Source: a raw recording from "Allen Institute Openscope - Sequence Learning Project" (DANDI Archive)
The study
Head-fixed mice passively watch three 2 s greyscale natural movie clips (A, B, C) while a multi-plane two-photon microscope images four visual cortical areas at two depths each. Random-order sessions come before and after training on the fixed sequence A-B-C. The study asks whether cortical neurons come to predict a learned sequence, and whether this is common to several areas.

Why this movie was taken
It is one of many recordings, an unselected excerpt about 60 min into a random-order session with no earlier training on record. Awake female mouse 686385, 157 days old, Cux2-CreERT2;Camk2a-tTA;Ai93; GCaMP6f in upper-layer excitatory neurons brightens when a cell fires. Single plane in lateromedial visual cortex (LM), 260 µm deep. Left: fluorescence, fixed contrast. Right: dF/F against each pixel's median in this clip, black 0% to white +28%; flickering speckle is noise. 142 frames, about 0.42 s apart, 0 to 59.25 s, each averaging 4 raw frames, so faster events are blurred; smoothed, borders cropped, motion-corrected by the authors, bleaching uncorrected. Pixels 1.14 µm. Stimuli change every 2 s from 0.8 s (A, C, A, grey, A, grey, C, C, C, A, B, grey, grey, A, C, grey, grey, grey, B, A, grey, C, A, C, A, C, grey, A, B, A). Recorded running speed is 0 throughout.

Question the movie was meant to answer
Which cells, if any, change fluorescence during the clips or grey screen, when, and is any change repeated with the same stimulus?

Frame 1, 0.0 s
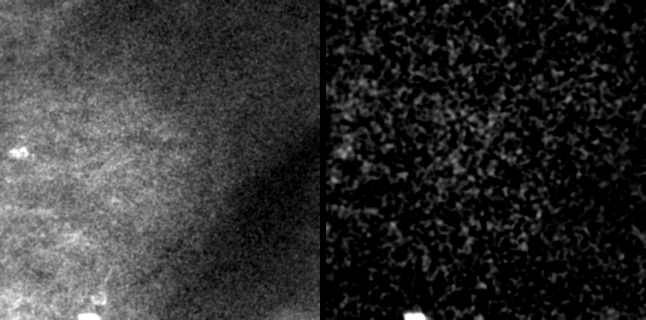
This is a patch of layer 2/3, perhaps near its lower border, in LM, a higher visual area that receives direct input from primary visual cortex. Its Cux2-lineage excitatory neurons carry GCaMP6f: spikes open voltage-gated calcium channels, calcium binds the sensor and fluorescence rises, then decays over hundreds of milliseconds as calcium is pumped out. In other recordings such neurons fire sparsely and prefer particular image features, so each clip should recruit few cells. With no earlier sequence training on record and a random order, this excerpt tests clip responses and spontaneous firing before any learned prediction.

At this moment most of the tissue is quiet, but one cell, cut by the edge of the field, is already strongly active, bright in fluorescence and saturated in dF/F. The recording's stimulus list puts clip C on screen since 1.2 s before this frame, so either C or spontaneous firing could lie behind it. Its ring-shaped neighbour, probably a soma with a sensor-poor nucleus, shows no comparable rise. A distant bright pair of spots is only weakly above its median, so its brightness is mostly resting signal. The haze between is mainly neuropil, axons and dendrites; the broad dark band is probably the shadow of an overlying blood vessel.

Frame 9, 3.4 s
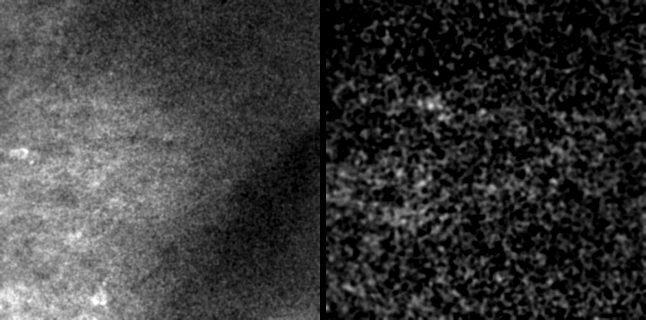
The upper-layer neurons stay mostly quiet through clip A, and no soma fires a clear burst. One mid-field soma creeps up weakly from late A to 2.9 s, just into C, and is not followed by a stronger event. The few faint spots at 1.3 s are gone by 1.7 s, and the whole field is dimmest around 2.1 s, so nothing here counts as a response to A.

The edge cell's burst winds down over two frames: less than half of its excess is left at 0.4 s and little at 0.8 s. That stepwise fall is what calcium clearance should look like, since GCaMP6f in visual cortex loses half its signal in roughly 0.14 to 0.35 s (PMC4177405), so real firing is the better reading than a slip out of view.

At 3.4 s, about 0.6 s into clip C, a diffuse rise of nearly 3% spreads through the mid-field haze, with one brighter patch. Axons and dendrites driven together by the clip could produce this. The ring cell looks the same as usual, so a focus shift is not needed to explain it. Only a repeat at later C presentations would support a visual response.

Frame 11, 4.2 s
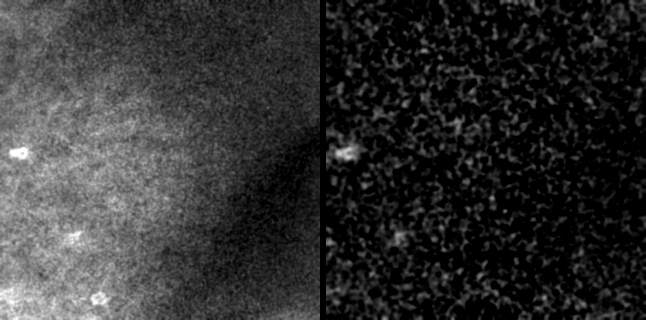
The bright pair near the field margin is now the clearest candidate for an active neuron. Its signal begins to rise at 3.8 s and is well above its median by 4.2 s, about 1.4 s into clip C. A gain over two successive frames, confined to this structure, fits calcium building up over several spikes, perhaps as the clip reaches a feature the cell prefers. It was also slightly raised at 0.0 s, about 1.2 s into the previous C. A second small soma, between the pair and the ring-shaped cell, begins to rise at 3.8 s and is clearer at 4.2 s, though much weaker than a full burst.

The ring cell neither brightens nor changes its image beyond frame-to-frame noise, so a shift in focal depth is an unlikely source of these rises.

The diffuse neuropil rise at 3.4 s has about halved by 3.8 s and is down to a third by 4.2 s, although C is still playing. That fits a brief volley near the start of the clip followed by normal calcium clearance, rather than a sustained response. Later C presentations, starting at 12.8 s, will test whether the pair and the neuropil respond again.

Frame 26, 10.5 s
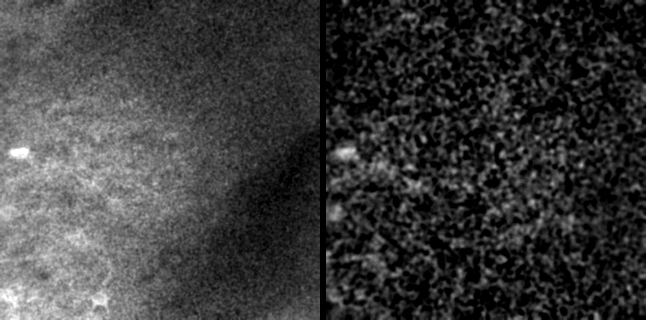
Several upper-layer neurons fire almost together as the second clip A ends. At 6.7 s, about 1.9 s into A, a mid-field soma and a cell in the field corner are near saturation in dF/F, while the small soma between the pair and the ring cell and the bright pair are also raised. The corner cell had begun by 5.9 s and the pair by 6.3 s. At 7.1 s, just into grey, the small soma is at its strongest as the others fade, and all are close to baseline by 7.6 s. A late feature of A could recruit such a group, and so could a shared swing in excitability; the first A gave no comparable burst. The ring cell does not change, so movement cannot explain it.

The pair rises once more at 10.5 s, about 1.7 s into the third A, so it is not driven by C alone.

Other cells fire for about one frame each: a soma beside the vessel shadow at 8.8 s, at A's onset, and a round mid-field soma at 9.2 s, about 0.4 s into A, with a weak patch near the far margin.

Neuropil falls almost 3% below its median in grey, then climbs to about 3% above it by late A. Visual drive could do this, but the first A showed no such climb.

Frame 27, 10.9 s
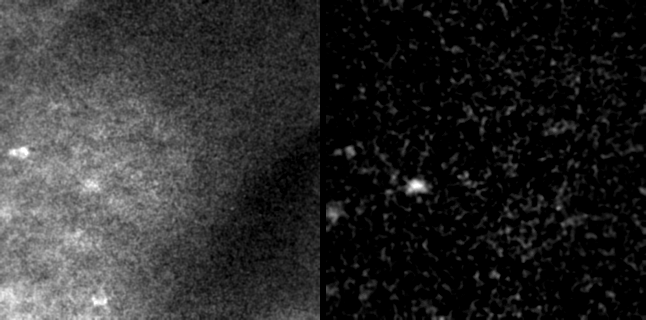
The mid-field neuron that burst at the end of the previous A fires again at the end of this one. It is already clearly raised at 10.5 s, late in A, and nearly saturates dF/F at 10.9 s, around the switch to grey at 10.8 s, while the surrounding neuropil falls. A local jump against a falling background fits a burst of spikes loading this cell with calcium. Because firing began before the clip ended, a late feature of A is a better candidate than A's offset. Two matching events are suggestive, but the first A gave only a weak late rise, so spontaneous firing remains possible.

The bright pair loses most of its signal and splits back into two spots, while a patch at the field edge stays raised through both frames.

Neuropil drops from about 3% above its median to 1% below it within one frame. GCaMP6f can halve in 0.14 to 0.35 s (PMC4177405), so the end of a shared input could account for this. The ring cell's image is no different from usual, so nothing points to a depth shift.

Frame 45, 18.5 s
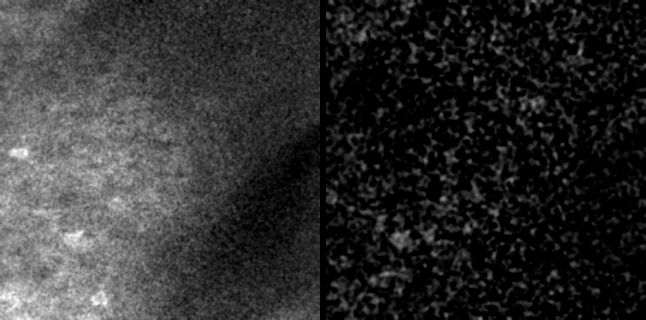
The mid-field neuron's burst ends quickly: its signal is back near its median by 11.8 s, as expected when spiking stops and calcium is pumped out. It stays inactive through three consecutive C clips, so nothing links it to C. The bright pair also shows no clear rise in any of the three, which weakens the case for a reliable C-driven response.

The small soma between the pair and the ring cell is weakly raised from 17.6 to 18.5 s, late in the third C, together with branching neuropil near the field margin at 18.1 s. It did not rise in the two C clips before, so this is at best an occasional late-C response.

A soma beside the vessel shadow fires briefly at 16.8 s, just as one C gives way to the next. It is the cell that fired at 8.8 s, at the onset of A.

Neuropil stays low for most of this stretch, as low in the first C, at 13.9 s, as in grey at 12.2 s, and reaches its median only at 18.5 s. The early-C rise seen at 3.4 s is absent from all three clips. The local network is probably in a less responsive state, or visual drive to these processes is weak.

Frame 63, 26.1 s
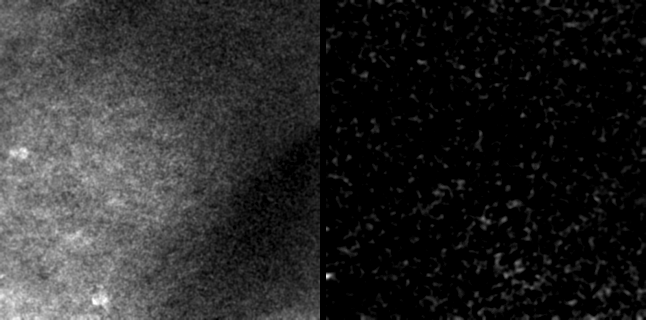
A sequence of different neurons fires through clips A and B and into grey. During A, a soma near the ring cell fires at 19.3 s, about 0.5 s in; a soma in the dim region far from the bright pair follows at 19.8 s; and at 20.2 s a mid-field soma and the corner cell last active late in an earlier A are strongly raised. The dim-region cell fades by 20.6 s and rises weakly again at 21.0 s, so it may fire twice.

During B, another dim-region soma fires at 21.4 s, when the small soma between the pair and the ring cell is weakly raised for a second frame. The bright pair then gives its strongest event so far: at 22.7 s, about 1.9 s into B, its two spots fuse into one saturated body, and the signal is mostly gone by 23.1 s. Having also risen in C and late in A, it is selective for no single clip.

In grey, two neighbouring somata beside the vessel shadow are active, one weakly at 24.0 s and again at 25.2 s, the other near saturation at 24.8 s only. These are most likely spontaneous.

Neuropil is near its median through A and early B, somewhat low early in grey and lowest at 26.1 s, consistent with weaker visual drive or with network state.

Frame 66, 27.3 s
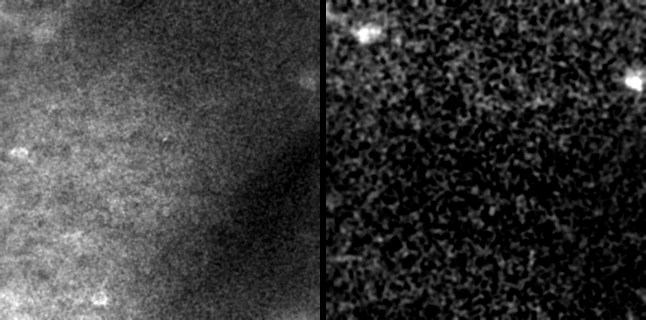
Two neurons at opposite sides of the field become active together at 27.3 s, about 0.5 s into clip A. Each makes a compact, soma-sized rise near saturation in dF/F, and each is faintly visible in fluorescence where neither stood out at 26.9 s. The bright pair and ring cell change little in comparison, so a depth shift is an unlikely cause. Bursts triggered by an early feature of A would fit, though coincident spontaneous firing remains possible. The cell near the far margin lies about 60 µm from the dim-region soma active at 19.8 s, so it is a different neuron, but the same spot rose weakly at 9.2 s, about 0.4 s into an earlier A. That makes it a first candidate for a repeated early-A response, although the A between them gave none.

The soma beside the vessel shadow that fired at 8.8 and 16.8 s fires again for one frame at 26.9 s, once more around a stimulus switch.

Neuropil already begins to recover at 26.5 s, still in grey, then is raised more broadly at 26.9 s and mainly in the half with the two active cells at 27.3 s. A may add to this rise but did not start it, which supports a drifting network state.

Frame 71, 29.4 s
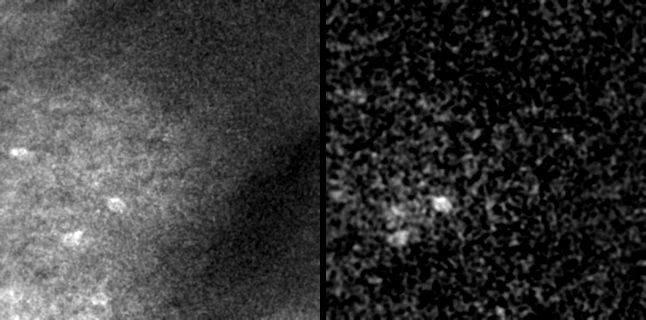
The cell that fired near the field corner at 27.3 s becomes active again near the end of A. Its signal falls to a faint remnant by 27.7 s, returns strongly at 28.6 s, about 1.8 s into the clip, and is mostly gone by 29.0 s. Two brief bursts fit, because GCaMP6f can lose most of its signal within one frame interval. Its partner at the opposite side lingers weakly until 28.6 s without a second burst, so the two are not consistently coupled.

Soon after the switch to C, a mid-field soma and the small soma between the pair and ring cell become more active. Both are weakly raised at 29.0 s and clear at 29.4 s, about 0.6 s into C, when the neuropil around them rises too. The neuropil rose at this phase of the first C as well, though not in the three C clips between, so an occasional early-C response is possible. The mid-field soma is the one that fired at 20.2 s, 1.4 s into A, so it is not tied to C. The ring cell looks blurred at 28.6 s, before the rise, but normal again at 29.4 s, so a depth shift does not explain the two somata.

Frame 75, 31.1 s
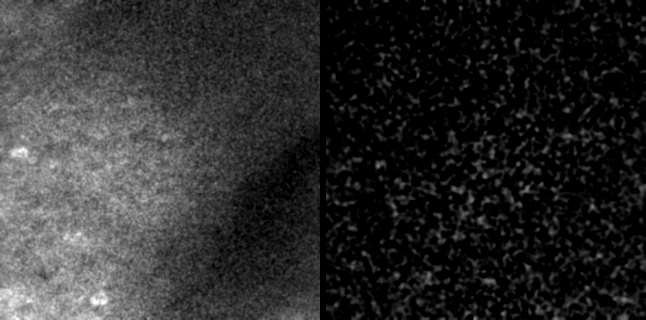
The mid-field soma and the small soma between the pair and the ring cell stop firing, or nearly so, while clip C is still playing. The mid-field soma declines in steps: still raised at 29.8 s, a faint trace at 30.3 s, and gone by 30.7 s. That gradual fall fits calcium clearance after a short early burst, so real activity is the likely cause.

The bright pair rises moderately at 29.8 s, about 1.0 s into C, with little left at 30.3 s. It rose at a similar phase of the first C, but its silence throughout the three consecutive C clips makes a reliable preference doubtful. A soma in the dim region also rises at 30.7 s only, at the end of C. It is the cell that fired at 21.4 s, early in B, so it has no clear preference either.

Neuropil eases from about 1% above its median late in C to just below it at 31.1 s, about 0.3 s into grey. The step is small and could reflect lost visual drive or ordinary fluctuation.

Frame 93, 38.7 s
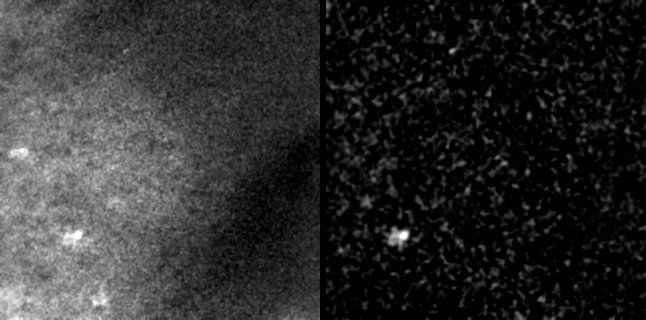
Upper-layer neurons keep firing sparsely through six seconds of grey, so much of this activity is probably spontaneous. The edge cell beside the ring cell, probably the one active at 0.0 s, is raised from 31.5 to 32.8 s, strongest at 31.9 and 32.4 s; a rise over several frames fits firing better than a slip into view. At the far margin a cell begins to rise at 34.5 s, is near saturation from 34.9 to 35.7 s and still raised at 36.1 s, the longest event so far. A soma beside the vessel shadow is active from 34.0 to 34.9 s, and its neighbour at 35.7 and 36.1 s.

A mid-field soma is already raised at 36.6 s, before clip B begins at 36.8 s, and peaks at 37.4 s, so B did not start it. The bright pair rises at 37.8 s, about 1.0 s into B, with a thin process and a band of neuropil beside it. The small soma then fires strongly at 38.2 and 38.7 s, late in B; its weak rise in the first B came much earlier, so B tuning is unproven.

Neuropil recovers at 34.5 s, in grey. It is about 2% raised through mid-B and near its median at 38.7 s, while the small soma is still bright, so that burst is not a spillover of the neuropil signal.

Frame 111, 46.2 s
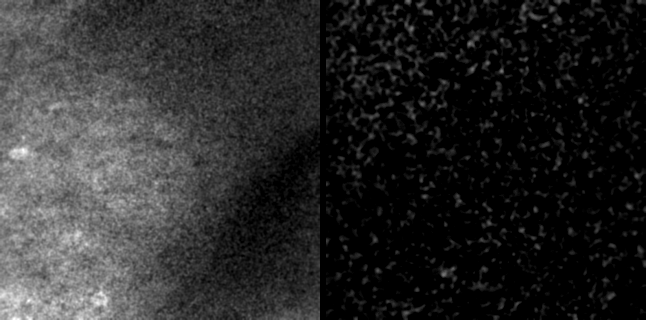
The small soma between the bright pair and the ring cell ends its burst: its signal has dropped to about a third by 39.1 s and is back near its median by 39.5 s, ample time for calcium to be pumped out. Clip A, now playing, recruits no clear soma, though a band of mid-field neuropil rises at 40.8 s, as A ends.

During C, a mid-field neuron is strongly active at 43.7 s, about 0.9 s in. It is the cell that fired 0.6 s into an earlier C, but it also fired in A at 20.2 s and missed other C clips. A smaller soma near the ring cell rises weakly with it. The bright pair follows at 44.1 s, about 1.3 s into C, the phase at which it rose in the first C.

In the next clip A, a soma near the ring cell fires at 45.4 s, about 0.6 s in. The same cell fired 0.5 s into A at 19.3 s, a closely matched repeat, although the A clips between gave none.

Neuropil is raised by about 2% from 43.3 to 44.1 s, as it was early in some other C clips. It also rises in grey at 41.2 s and is low in A at 39.9 and 46.2 s, so visual drive probably adds to changing network state.

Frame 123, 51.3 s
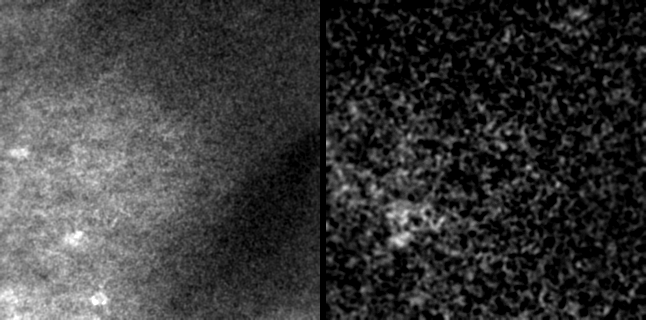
Clip C, about 0.5 s in at 51.3 s, now coincides with renewed activity in the small soma between the bright pair and the ring cell. The neuropil around it, with branching patches that may be dendrites or axons, rises too. The pair and ring cell gain little and the ring cell looks as usual, so local firing with synaptic drive is a better explanation than a focus shift.

This soma and nearby neuropil rose at almost the same phase of C at 29.4 s. Neuropil was also raised early in C at 3.4 and 43.3 to 43.7 s, so four of the eight C clips so far show an early rise of 2 to 3%. In the three consecutive C clips neuropil stayed below its median, and in the previous C it reached less than 1% at 47.5 s while the small soma stayed silent. An early-C volley is therefore a candidate, but one that appears only in some presentations. The soma's late-B burst shows it is not exclusive to C.

Before this, from 46.2 to 50.4 s, no soma stands out. Neuropil is low to near its median through C and makes one brief 2% rise at 49.2 s, about 0.4 s into A. A weak corner patch at 51.3 s needs a second frame.

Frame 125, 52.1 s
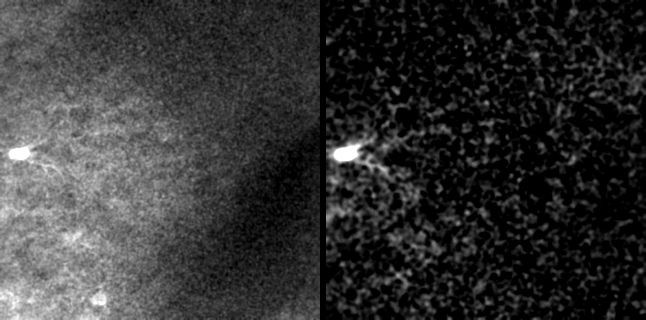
The bright pair now proves to belong to a single neuron firing a strong burst about 1.3 s into clip C. Its signal is near its median at 51.7 s, but by 52.1 s the two spots have fused into one saturated body, as they did at 22.7 s, and now thin, branching dendrites light up with it. Action potentials probably spread back into these dendrites and open calcium channels there. The ring cell gains little, so a depth shift cannot explain such a rise, and the structure can be read as a soma with its dendrites.

This cell was also raised 1.0 to 1.4 s into C at 0.0, 4.2, 29.8 and 44.1 s, which favours a mid-C feature. Its silence in the three consecutive C clips and in the previous C, and its bursts late in A and B, argue against a reliable or exclusive preference. All its clear rises so far have come during clips and none has begun in grey, so some visual drive is likely.

The small soma peaks at 51.7 s, when neuropil is at its highest for this C, and is mostly back to baseline by 52.1 s, as expected of a brief early-C burst. The corner patch did not persist.

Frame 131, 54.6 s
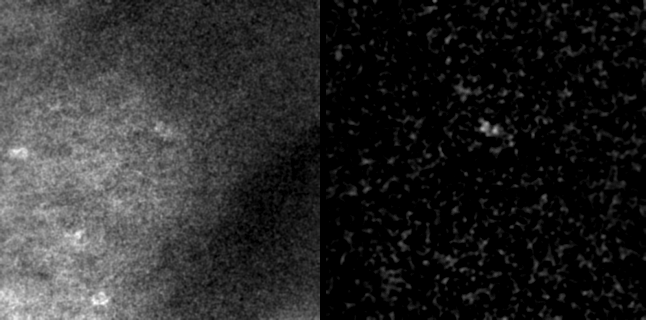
The neuron behind the bright pair ends its burst and clears its calcium within about a second. At 52.5 s, late in C, the soma is still well raised while the dendritic signal has fallen to about a fifth of its peak, close to noise. Thin dendrites have more membrane per volume for pumping calcium out, so faster clearance there is plausible, but the soma was saturated at 52.1 s, which hides how far it has already fallen. The soma is back near its median by 52.9 s, just into grey, so firing did not visibly continue.

A mid-field soma then fires in grey. It is faint at 53.8 s, nearly saturated at 54.2 s, about 1.4 s after C ended, and reduced to a remnant at 54.6 s, before A begins. That sequence fits a short, probably spontaneous burst. A neighbouring patch rises weakly with it, perhaps a dendrite or a second cell. The small soma gains weakly at 53.8 and 54.2 s, also in grey.

Neuropil falls at 52.5 s, before C ends, and recovers slightly at 54.2 s in grey, again pointing beyond the stimulus.

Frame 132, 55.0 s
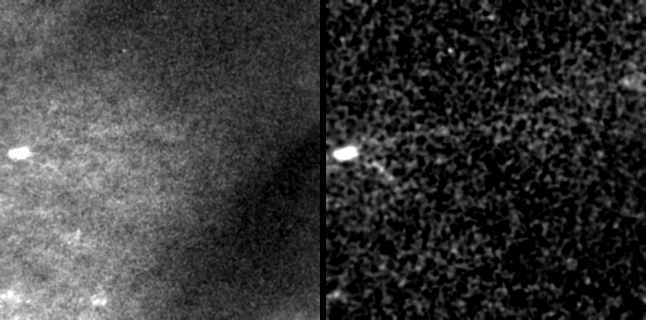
The neuron behind the bright pair fires a second strong burst, about 3 s after its burst in clip C. Its soma goes from near its median at 54.6 s to saturated at 55.0 s, again fused into one body, and a thin dendrite pointing toward mid-field rises with it. Spikes spreading back from the soma would load both with calcium.

Clip A is only about 0.2 s old. Visual input could in principle reach LM that fast, but the frame averages about 0.4 s, so the firing may have begun before A's onset. This cell's earlier rises in A came late in the clip, and it changed little early in A at 27.3 s. Spontaneous firing is therefore at least as likely as an A response, and a strict C preference is further weakened.

The ring cell looks no different from usual and gains no dF/F, so movement cannot explain this burst. The mid-field soma's remnant is gone. Neuropil climbs from about 1.5% below its median to 2.5% above it, perhaps with A's onset, and a weak patch rises at the far margin where a cell fired early in A at 27.3 s.

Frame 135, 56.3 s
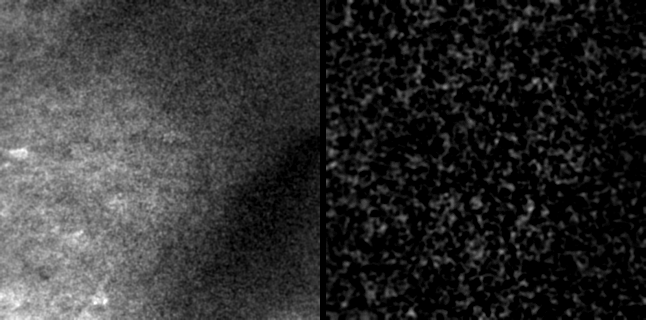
The neuron behind the bright pair stops its strong firing early in clip A and clears its calcium within about a second. Its dendrite is already indistinguishable from background at 55.5 s, while the soma remains moderately raised as a small ring before returning near its median by 55.9 s. The ring suggests a sensor-filled cytoplasm around a sensor-poor nucleus, so the two spots seen at rest are probably opposite sides of one soma's rim. The dendritic signal again disappears first, although it also started much closer to the noise.

The cell stays quiet at 56.3 s, about 1.5 s into A, a phase at which it rose in two earlier A clips. This further weakens a reliable late-A response.

A weak patch at the opposite margin, raised at 55.0 and 55.5 s, is gone by 55.9 s. It sits where a cell fired strongly 0.5 s into A at 27.3 s and rose weakly 0.4 s into A at 9.2 s, so this may be an early-A response that varies in strength and is often absent. No soma stands out afterwards. Neuropil peaks at 55.5 s and falls back toward its median by 56.3 s although A continues, so the clip does not sustain visible population activity here.

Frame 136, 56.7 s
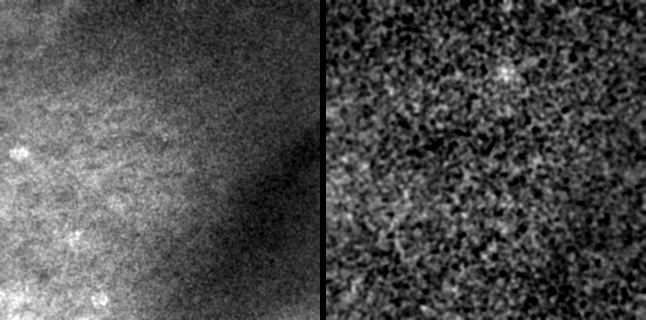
The neuropil, the mesh of axons and dendrites around the somata, brightens across the whole field within one frame, by nearly 7%, more than twice any earlier neuropil rise. This comes about 1.9 s into clip A, at the switch to B at 56.8 s, so late A input and B's onset cannot be separated, and visual input may not have had time to arrive. The neuropil was near its median at 56.3 s.

Earlier rises were usually strongest where the tissue is brightest; this one is almost proportional everywhere, even across the vessel shadow. A synchronous volley or change in network state could reach all processes at once. Neuropil activity in mouse visual cortex is known to be coherent over at least 200 µm (PMC5519560). The ring cell matches its usual image less well here than in any other frame, however, so movement in depth, or a brief change in brightness of the whole image, may contribute even with no running recorded.

Against this broad rise, one soma-sized patch in the dim region stands out moderately. It may be a cell starting to fire, but it barely shows in fluorescence and needs a second frame. Neither the bright-pair neuron nor the ring cell shows a clear burst.

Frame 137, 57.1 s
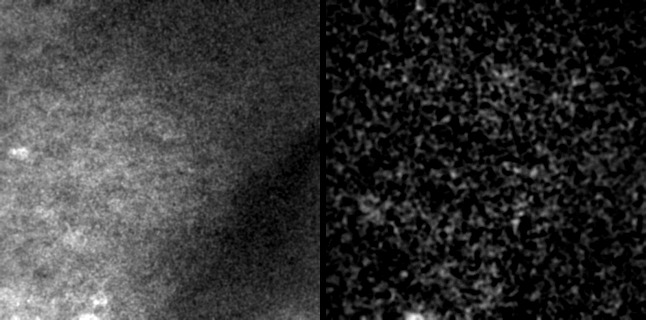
The edge cell beside the ring cell becomes strongly active about 0.3 s into clip B. It is inconspicuous at 56.7 s but stands out in fluorescence and saturates dF/F at 57.1 s, while most of the neuropil dims. The ring cell stays in place, gains little and has regained its usual appearance, so a slip into view is unlikely, and a burst of spikes is the better reading. B's onset could drive it, but the same cell probably also fired in grey at 31.9 to 32.4 s, and one event cannot separate B from spontaneous firing.

The soma-sized patch in the dim region keeps only a faint trace, so it may have been a brief, weak burst. About three quarters of the broad neuropil rise is lost within one frame, leaving neuropil still a little above its median. GCaMP6f halves in roughly 0.14 to 0.35 s in visual cortex (PMC4177405), so one short, shared volley could fade this fast, and the speed alone does not point to movement. The altered look of the ring cell in the previous frame keeps a brief depth shift possible.

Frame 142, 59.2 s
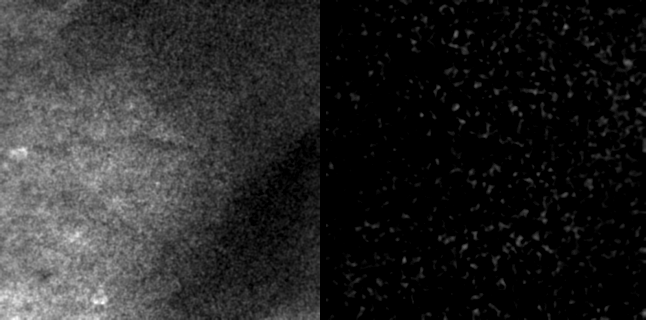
The edge cell beside the ring cell loses its excess signal by 57.6 s, while B is still playing. A very brief burst with fast clearance could do this; its earlier events at 0.0 s and around 32 s faded over several frames, which suggests a real active cell, although one cut by the border remains open to movement.

Upper-layer neurons then stay nearly silent through the rest of B. Neuropil is raised diffusely at 57.6 s and settles afterwards. A small mid-field soma shows a weak ring at 58.8 s, around the switch to A, and is gone by 59.2 s, so firing is unproven.

About 0.4 s into A, neuropil falls to 3% below its median almost everywhere. It had risen near most other A onsets, so this is no consistent A response; network state is the likelier cause, and bleaching is too slow and not evident in the recording.

Overall, cells fire sparsely, in grey about as often as in clips. The bright-pair neuron in mid-C, neuropil early in C and two cells early in A are the best repeated candidates, and each fails in some presentations.

